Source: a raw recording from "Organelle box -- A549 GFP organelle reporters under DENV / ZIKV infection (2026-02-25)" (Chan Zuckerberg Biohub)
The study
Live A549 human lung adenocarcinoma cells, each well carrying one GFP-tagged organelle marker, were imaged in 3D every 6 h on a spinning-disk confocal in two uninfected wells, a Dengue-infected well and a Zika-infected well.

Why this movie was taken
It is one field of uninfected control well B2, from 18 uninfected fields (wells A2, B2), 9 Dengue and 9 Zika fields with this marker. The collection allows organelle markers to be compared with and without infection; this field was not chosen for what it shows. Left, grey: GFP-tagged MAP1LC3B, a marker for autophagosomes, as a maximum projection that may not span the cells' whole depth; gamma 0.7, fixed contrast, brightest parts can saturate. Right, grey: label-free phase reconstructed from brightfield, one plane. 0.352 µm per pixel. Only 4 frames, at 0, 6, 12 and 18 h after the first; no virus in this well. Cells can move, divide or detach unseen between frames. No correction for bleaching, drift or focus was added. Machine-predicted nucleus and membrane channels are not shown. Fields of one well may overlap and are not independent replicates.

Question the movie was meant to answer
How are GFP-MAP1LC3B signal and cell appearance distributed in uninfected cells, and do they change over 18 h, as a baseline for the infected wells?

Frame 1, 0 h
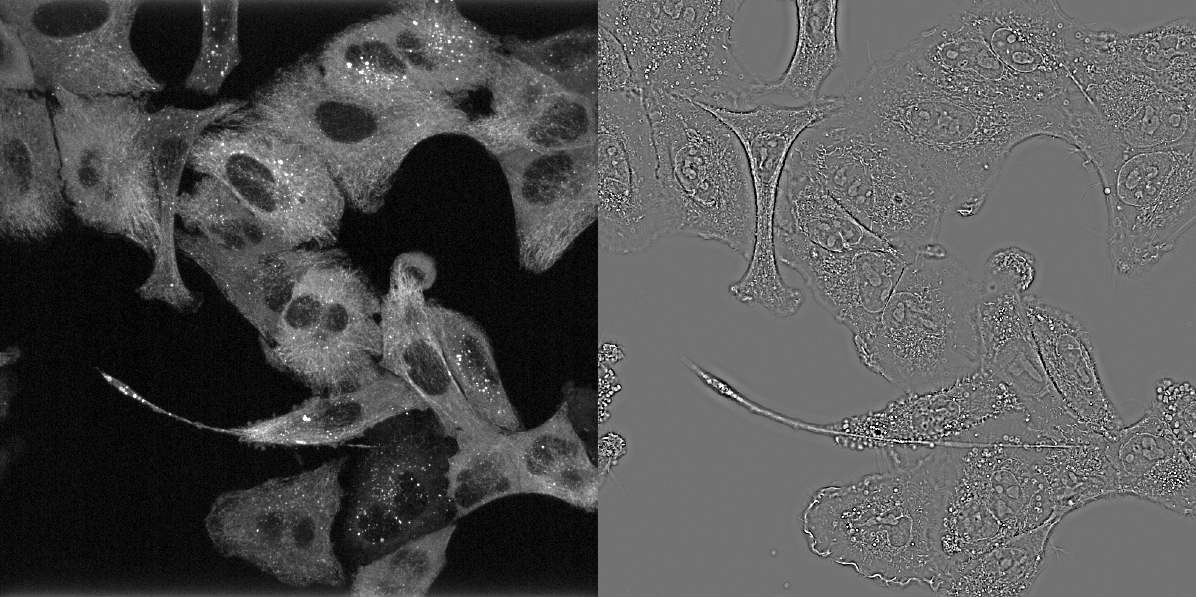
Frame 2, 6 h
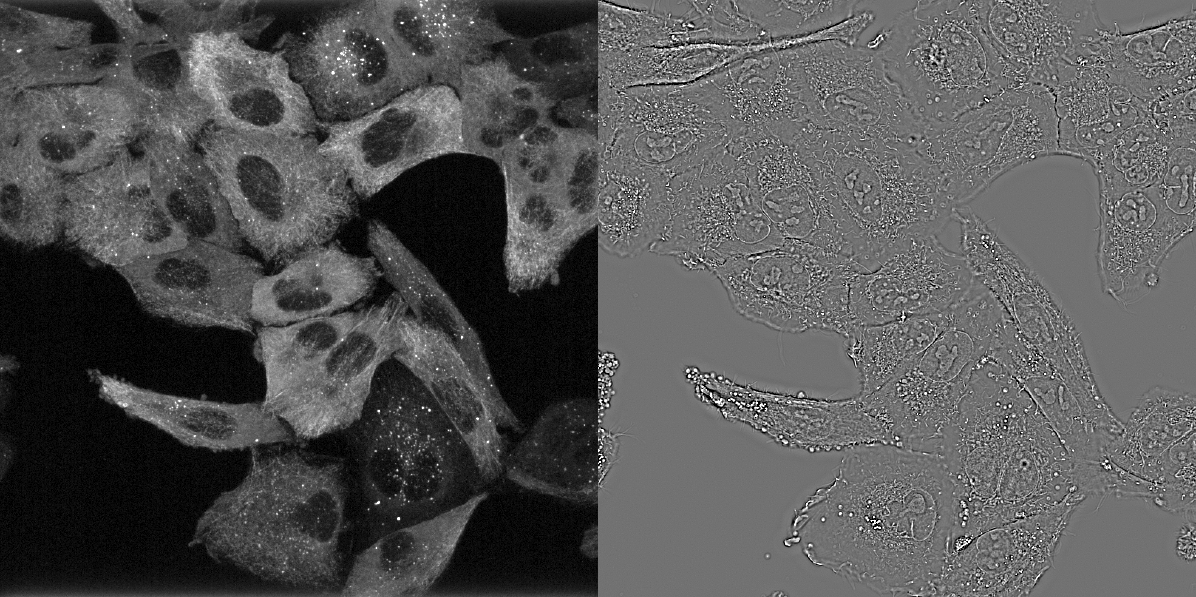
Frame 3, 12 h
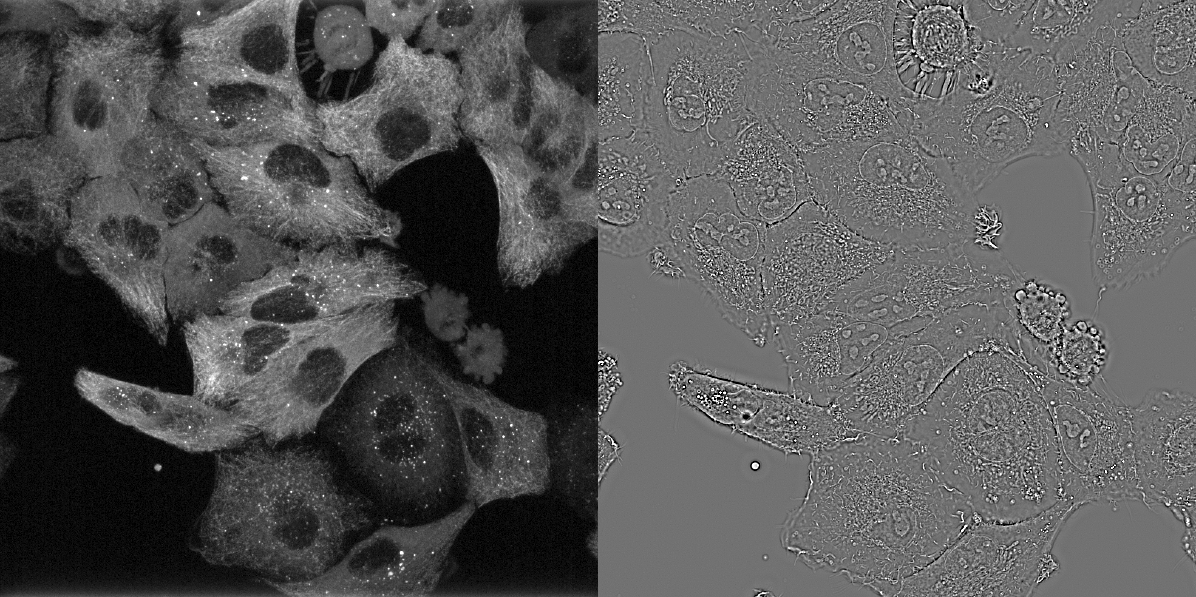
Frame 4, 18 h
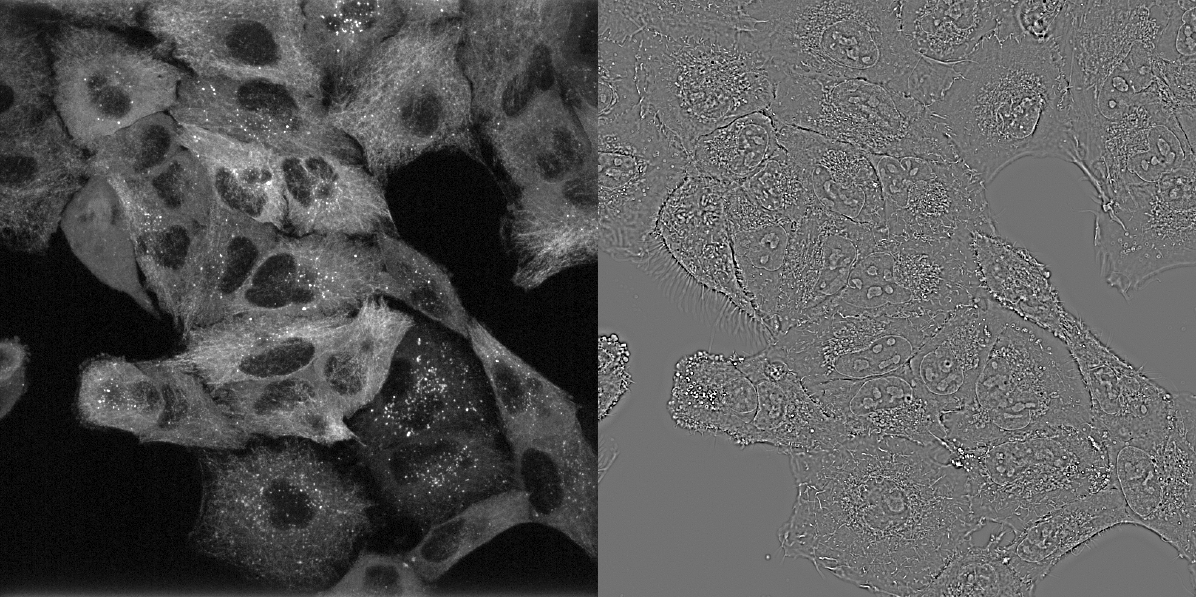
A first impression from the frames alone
A low-diffuse, puncta-rich LC3B state lasts at least 12 h, and its puncta look about as bright as those of neighbours. Frames: one binucleate cell has much less diffuse LC3B than its neighbours at 0, 6 and 12 h but many puncta, and two such cells occupy its place at 18 h. By eye its puncta are about as bright as those of brighter cells. If the cell only expressed less marker, its puncta should dim along with its cytoplasm. Similar puncta over a depleted cytoplasm would instead suggest that a larger share of LC3B is membrane-bound, through sustained lipidation or slow lysosomal clearance. Inference: this could be a stable, perhaps heritable autophagy state in uninfected cells, which could be mistaken for an infection effect in the virus wells. Display gamma, saturation and the projection limit the brightness comparison.

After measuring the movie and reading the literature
Dim lung cell keeps bright autophagy spots
In uninfected lung cancer cells, one cell with much less of the general green autophagy-marker glow than its neighbours kept spots as bright as theirs for at least 12 hours, and a few similar cells occur in other fields; the cell has little visible marker overall, but why its spots did not dim with the rest is untested.

The tests that would name a cause cannot be run: there is no untagged, non-lipidatable, drug-treated or tandem-reporter control, and frames are 6 h apart. What follows is about pattern, not mechanism.

LC3B is soluble until it gathers on autophagosomes or other dense bodies, which appear as spots. The first reader saw a binucleate cell with dark cytoplasm and spots as bright as its neighbours', lasting at least 12 h. That holds. Diffuse signal is 45-66 units at 0-12 h, against 114-133 in the cell beside it, while median spots are about 1800-2100 against 1500-1800. The spots hold a larger share of signal than in any neighbour of the same frame, in 5 of 5 outlines against 27, though barely so at 12 h. I tested the obvious dull explanation, that everything in the cell is simply dimmer: neighbours' spots, scaled down and planted in the dim cell, were too few in 29 of 29 comparisons, while unscaled ones were recovered. These comparisons share one or two dim cells.

Two measurements limit the reader's interpretation. Spot number is ordinary in 4 of 5 outlines, so the cell is 'puncta-rich' only relative to its cytoplasm. And dissolving every visible spot would brighten the cytoplasm at most 1.3-fold, against a gap of 1.6- to 7-fold. Visible membrane capture is not why the cell is dim; it has less visible GFP in total. Low expression is simplest, but it must be joined to bodies that do not track the soluble pool. High lysosomal turnover would also fit, as would LC3-p62 aggregates (PMC6625982) or autofluorescent granules.

Comparable cells appear in 4 of 5 other movies, hand-picked. The best stays dim with 10-16% of signal in spots for 18 h in the same well. In the other well two cells at 6 h are followed by four at 12 h, but these began only moderately dim, the whole field dimmed too, and division was not seen. Three dim cells had few or no spots, and spot share is a continuum. A discrete or heritable state is therefore not shown. The 18 h pair in the main movie cannot be traced to the earlier cell.

The projection could distort the share and mass balance, since it is not a volume sum, and saturation favours the dim cell against the brightest neighbours. It cannot easily create the contrast with the barely saturated cell beside it. A pooled correlation was dropped because simulation showed it to be blind.

The record is silent. Heterogeneity and a persistent low-GFP, high-flux class are published for an LC3B reporter in mammary cells (PMC7679376). What remains is a modest baseline warning: spot-to-diffuse ratio alone would flag some uninfected cells.

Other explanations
1. Sustained autophagy state, by high turnover or slow clearance (reader's idea): about 25%. For: highest spot share in its frame in 5 of 5 outlines; spots do not scale down; one such cell at all 4 times in uninfected2_4, 10-16%. Against: mass balance for visible sequestration; no discrete group. Turnover could lower total GFP, but flux is not measurable here. In uninfected1_4 two such cells are followed by four, but they began at 138-148 diffuse, not very dim, and the whole field's median fell from 207 to 138, so part of their dimming is field-wide; division was not seen.
2. Autofluorescent granules, or LC3/p62 aggregates without lipidation (PMC6625982): about 18%. For: brightness need not follow marker amount. Against uniform autofluorescence: 3 dim cells with few or no spots. Phase match at spots was absent, without a positive control. Untagged cells or G120A would decide; neither is available.
3. Display or projection artefact: about 2% as the whole cause. Neighbours in the same frames are controls, gamma was inverted, perinuclear signal is also low (90th percentile 88-114 against 151-167). Saturation (up to 59% of spots in some bright cells, 0-13% in the dim cell) understates bright cells; the cell beside it, 1-4% saturated, is the fair comparison.
4. Infection: not applicable in this uninfected well.

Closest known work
PMC7679376 (opened in passages), nearest: RFP-GFP-LC3B in human mammary cells. Same: heterogeneous reporter expression and autophagosome content in untreated cells; progeny of RFP-high/GFP-low cells stayed so over 7 days, GFP-positive cells gave both kinds. Different: tandem reporter, sorted populations, other cell type. Left as new: only that in single live A549 cells spot brightness stayed normal over a dim cytoplasm for 12 h.
PMC6625982 (opened in passages): LC3-I/p62 puncta without lipidation in autophagy-deficient HeLa; bears on rival 2.
PMC7710024 (opened in passages): LC3 assays in A549 under TGF-beta; the returned passages did not address this.
PMC7138195 (not opened, abstract opening only): autophagy in mitosis.

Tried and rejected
Not possible here: untagged control, G120A, bafilomycin, tandem reporter, frequent lineage imaging, raw 3D sums. Pooled brightness-background correlation: discarded after simulation. Spot density at bright background: filament texture passes the threshold (321 detections with no added spots). First injection test: output cut off, replaced by a check. Phase match: inconclusive. Parentage of the 18 h cells: unresolvable at 6 h spacing. A last literature search was refused, quota used.

